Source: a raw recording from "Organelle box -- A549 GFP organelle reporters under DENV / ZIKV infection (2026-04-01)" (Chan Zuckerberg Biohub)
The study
Live A549 human lung adenocarcinoma cells, each well carrying one GFP-tagged organelle marker (SEC61B, TOMM20, EEA1 or CLTA), were left uninfected or given dengue or Zika virus, and imaged in 3D every 6 h on a spinning-disk confocal. The collection allows organelles to be compared across conditions.

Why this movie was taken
It is one of 17 dengue fields with the TOMM20 marker, from well B3; nobody chose it for what it shows. Left: GFP-TOMM20 (mitochondrial outer membrane), a maximum projection that may not span the cells' whole depth, gamma 0.7, fixed contrast; the brightest parts can saturate. Right: label-free phase reconstructed from brightfield, one plane. Only 4 frames, at 0, 6, 12 and 18 h after the first; filming began a few hours after virus was added (exact delay and dose not given). 0.352 µm per pixel, each panel about 210 µm wide. No channel reports which cells are infected. No correction for bleaching, drift or focus; cells can move, divide or detach unseen between frames. The listed uninfected movies lack GFP in all frames.

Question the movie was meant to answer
Do the mitochondrial network and the cells' appearance and number change over 18 h in a dengue-exposed well, and if so, how?

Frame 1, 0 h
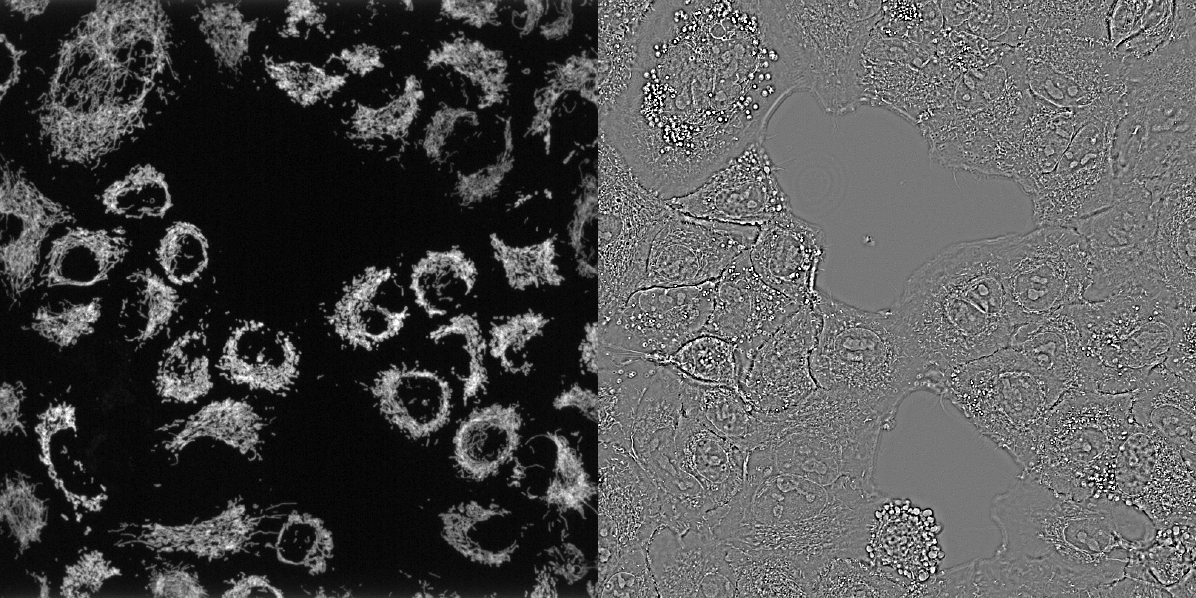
These A549 lung epithelial cells form a nearly continuous sheet, with two cell-free gaps bordered by thin, spread lamellae. TOMM20, part of the import complex on the mitochondrial outer membrane, outlines the mitochondria, which normally supply ATP, buffer calcium and carry MAVS, the adaptor for RIG-I-like sensing of viral RNA. Motors move them along microtubules, while mitofusins and DRP1 set the balance between fusion and fission. Dengue replicates on remodelled ER that touches mitochondria. In other work, its NS4B protein elongated mitochondria by limiting DRP1 activity, while its protease cleaved mitofusins, favouring fragmentation, so either outcome is plausible here.

A few hours after virus addition, most cells keep dense mitochondria in rings or crescents around the nucleus, leaving the periphery sparse. The close-up shows mainly short rods and tubules, with longer strands reaching outward from a few cells. One very large cell carries an extended filamentous network and many refractile vesicles or droplets; a smaller, compact cell beside the lower gap is packed with similar bodies, or is blebbing, yet retains a mitochondrial ring. This variety probably partly predates infection, since A549 cultures are heterogeneous. Which cells are infected is unknown, so this frame serves as an early reference, not an uninfected baseline.

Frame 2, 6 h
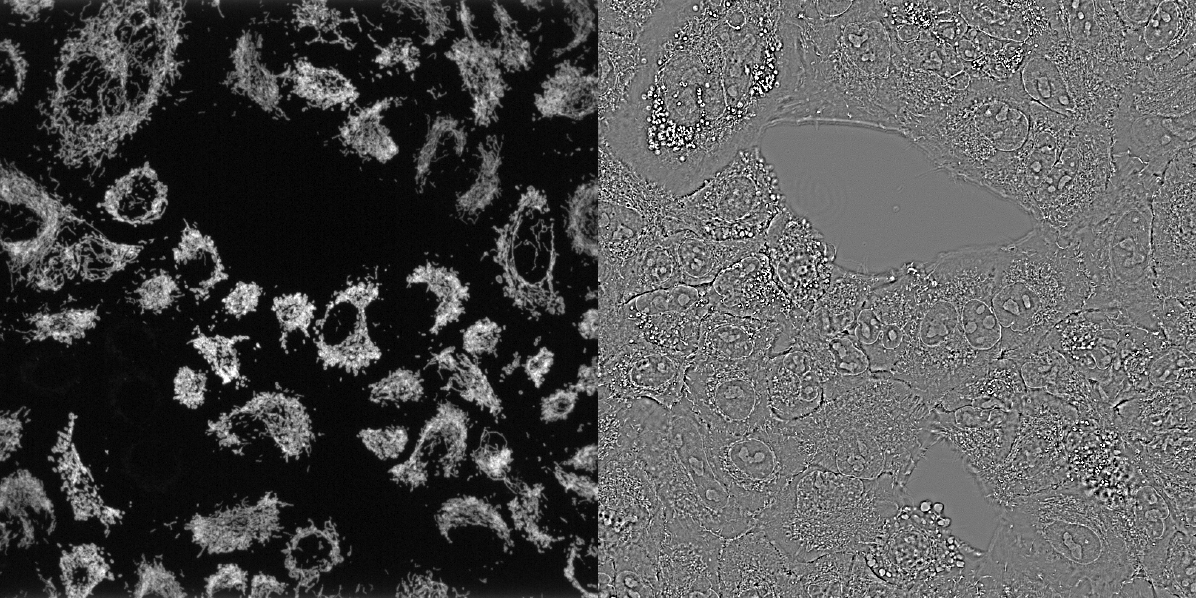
The cells are closing their gaps and probably dividing, with no field-wide mitochondrial collapse. Cells have advanced into the upper gap from both its upper and lower margins, cutting it by about a quarter although one edge drew back slightly, and the lower gap has shrunk to about a third. This probably reflects lamellipodial crawling and spreading, with crowding from new cells contributing. In the central group, several large mitochondrial rings have given way to more numerous, smaller compact masses, some near closely paired nuclei. Division between frames, with each daughter inheriting part of the network, would explain this, although no mitosis was caught and migration or rounding could contribute.

Mitochondria in these small masses are densely packed short rods, while neighbours keep longer tubules, and the very large cell retains its filaments. Crowding around the nucleus makes fission hard to judge, so neither dengue-driven elongation nor fragmentation is established. The compact cell by the lower gap has flattened, shows fewer refractile bodies and keeps its mitochondrial ring, arguing against it having been in terminal apoptosis at 0 h. A cell on the upper gap's margin has meanwhile become more vesicle-filled, so vesicle load is changing in both directions between cells.

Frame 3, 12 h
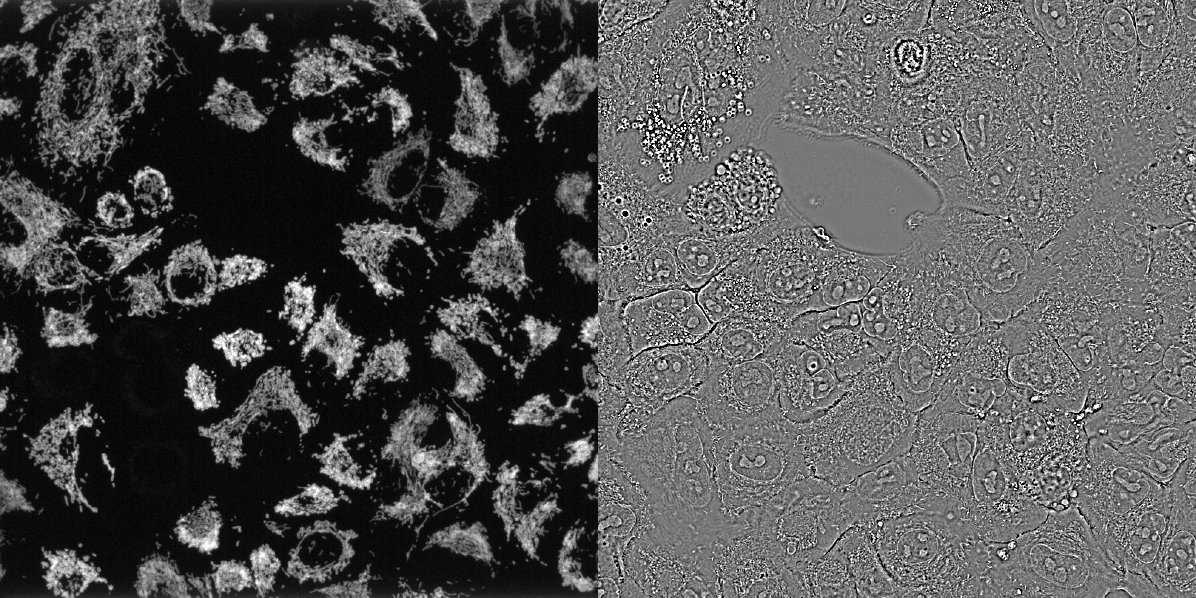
The epithelial sheet is nearly complete: cells have sealed the lower gap and nearly halved the upper one, with the largest advance at the end away from the very large cell, so migration and spreading remain active 12 h into the recording. The formerly refractile cell beside the lower gap now lies flat around an intact mitochondrial ring, strengthening the case for recovery. Left of the upper gap, one mitochondrial ring has been replaced by two smaller ones within a compact, vesicle-packed mass, probably after division, though binucleation is possible. A rounded refractile body has appeared above the gap. It is only about 10 to 13 µm across and lies over a wider, spread mitochondrial network, so a dying cell or a fragment resting on the sheet is likelier than a mitotic cell.

Mitochondrial shape is diverging between cells. Several carry discrete, stubby rods, suggesting fission or reduced fusion, while a neighbouring group extends long tubules. The very large cell, which has two large nuclei, keeps some filaments, but much of its network is now shorter rods, and its refractile vesicles have gathered mainly on one side. Dengue, stress or cell-cycle stage could contribute. Without an infection marker, neither viral elongation nor fragmentation can be assigned, and no widespread death is visible.

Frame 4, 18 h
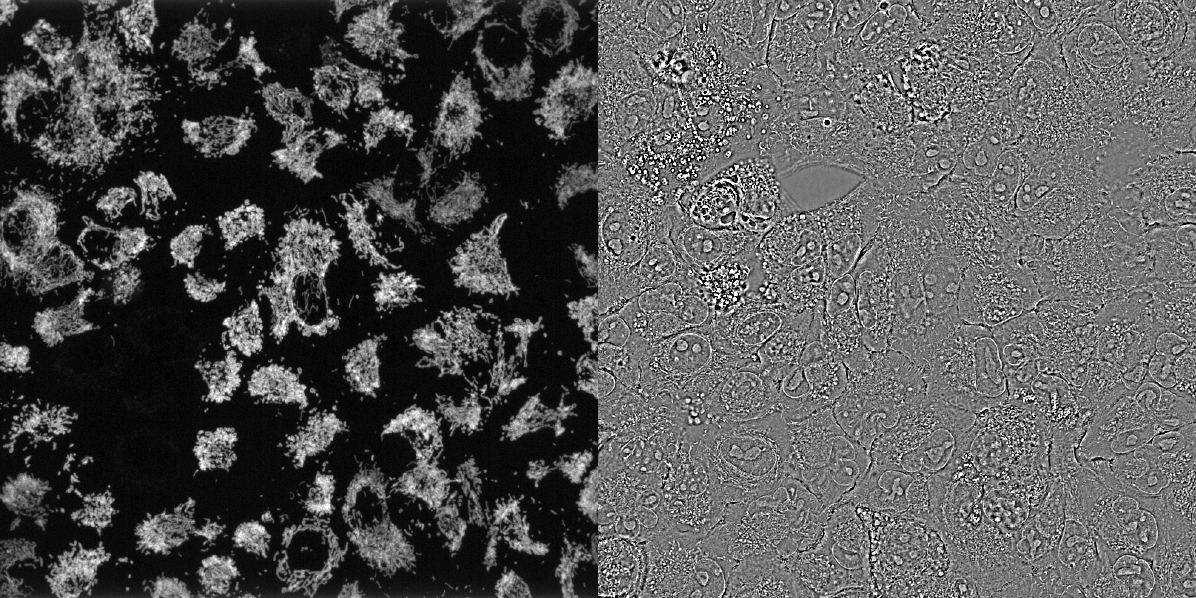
The cells have almost finished sealing the sheet, leaving only a lens-shaped remnant of the upper gap of about 285 µm². Crowding has probably increased, with more separate mitochondrial networks filling the field.

Many central cells hold short rods, as they did in earlier frames, so no field-wide shortening can be claimed. The clearest change is in the very large cell: its network is now mostly short, clumped pieces with loose fragments around it, continuing the loss of filaments seen at 12 h. The long strands in the lower-right group have largely disappeared from view. Fission outpacing fusion would fit, as would retraction during crowding and overlap by neighbours. Other cells still have fine tubules, including some crossing over a nucleus.

Several cells are more conspicuously vesicle-filled. Beside the remnant gap, the paired mitochondrial rings have become irregular clumps amid coarse refractile bodies and large vacuoles, probably reflecting stress. The cell that flattened beside the former lower gap has refractile bodies along its edges again, around an intact mitochondrial ring, so its earlier clearing was not lasting. Lipid droplets, endolysosomes or virus-induced vacuoles are all possible. Close to the 12 h rounded body lies an irregular refractile clump with dim TOMM20, perhaps the same body breaking up. A similar clump lies on the very large cell, and a vesicle-packed cell near the gap has hazy TOMM20, so a few cells may be dying. Most cells remain attached, so dengue's contribution stays unproven and widespread death is absent through 18 h.

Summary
A549 cells spread and crawl into free space, and their mitochondria are reshaped by fusion, fission and microtubule transport. Dengue's ER-based replication could tip that balance either way; in A549 cells its protease cleaves mitofusins [PMC4696832]. At 0 h the sheet had two gaps. Most mitochondria formed perinuclear rings or crescents of short rods and tubules, while one giant, apparently binucleate cell held long filaments. By 6 h both gaps had narrowed, and smaller, compact networks near closely paired nuclei suggested division, though no mitosis was certain. By 12 h the lower gap was sealed, a formerly refractile cell beside it had flattened with its mitochondrial ring intact, and the giant cell's filaments were shortening. By 18 h the upper gap was a small lens, the giant cell's network was clumped, several cells were packed with vesicles, and a few refractile clumps suggested local death. The flattened cell had regained vesicles. Fission outpacing fusion, retraction under crowding, stress or infection could each explain the giant cell's change. Most cells stayed attached, and their mitochondria stayed labelled.

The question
Partly. The sheet closed steadily, with open area falling from about 6,700 to 4,100, 1,800 and 300 µm², and the cells became more crowded. Separate mitochondrial masses are more numerous from 6 h, so cell number probably rose, although migration through the field edges, unlabelled cells and unseen losses prevent a firm count. Mitochondria clearly shortened in the giant cell, but short rods were present in central cells from the start and others kept tubules, so no field-wide change in length is established. Vesicle-filled cells and a few possibly dying ones stood out at 18 h, without widespread death. The movie cannot attribute any of this to dengue: infected cells are unmarked, and no uninfected movie has GFP. Phase images of uninfected wells also show gaps closing, rounded dividing cells and some vesicle-rich cells, so closure and growth are not dengue-specific; two uninfected fields overlap and count as one.

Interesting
1. The giant cell's refractile bodies surround its nuclear region at 0 h, form two clusters by 6 h, gather mainly on one side by 12 h and scatter by 18 h, as its filaments shorten from 12 h and then clump. This could mean organelle transport is failing in a polyploid or senescent cell. The sequence is clear, though neighbours overlap it at 18 h; the cause is speculative. Test it with microtubule, lipid-droplet and LAMP1 labels, DNA content and dengue staining.

2. Several lower-left cells are visible in phase but show almost no TOMM20 signal, only faint perinuclear outlines that are patchy at 0 h and clearer from 6 h. Reporter loss or silencing is likelier than absent mitochondria; I am fairly confident of the heterogeneity, not its cause. Test it with TOMM20 antibody and a membrane-potential dye.

3. The upper gap's margin is irregular at 0 h, becomes smooth and arched from 6 h and ends as a lens. A contractile actin cable may assist crawling, since epithelial cells favour purse-string movement at concave edges [PMC12527913], though spreading alone could produce this shape. Confidence is low. Test it by imaging actin and myosin every few minutes, with myosin II or Arp2/3 inhibition, in infected and uninfected sheets.

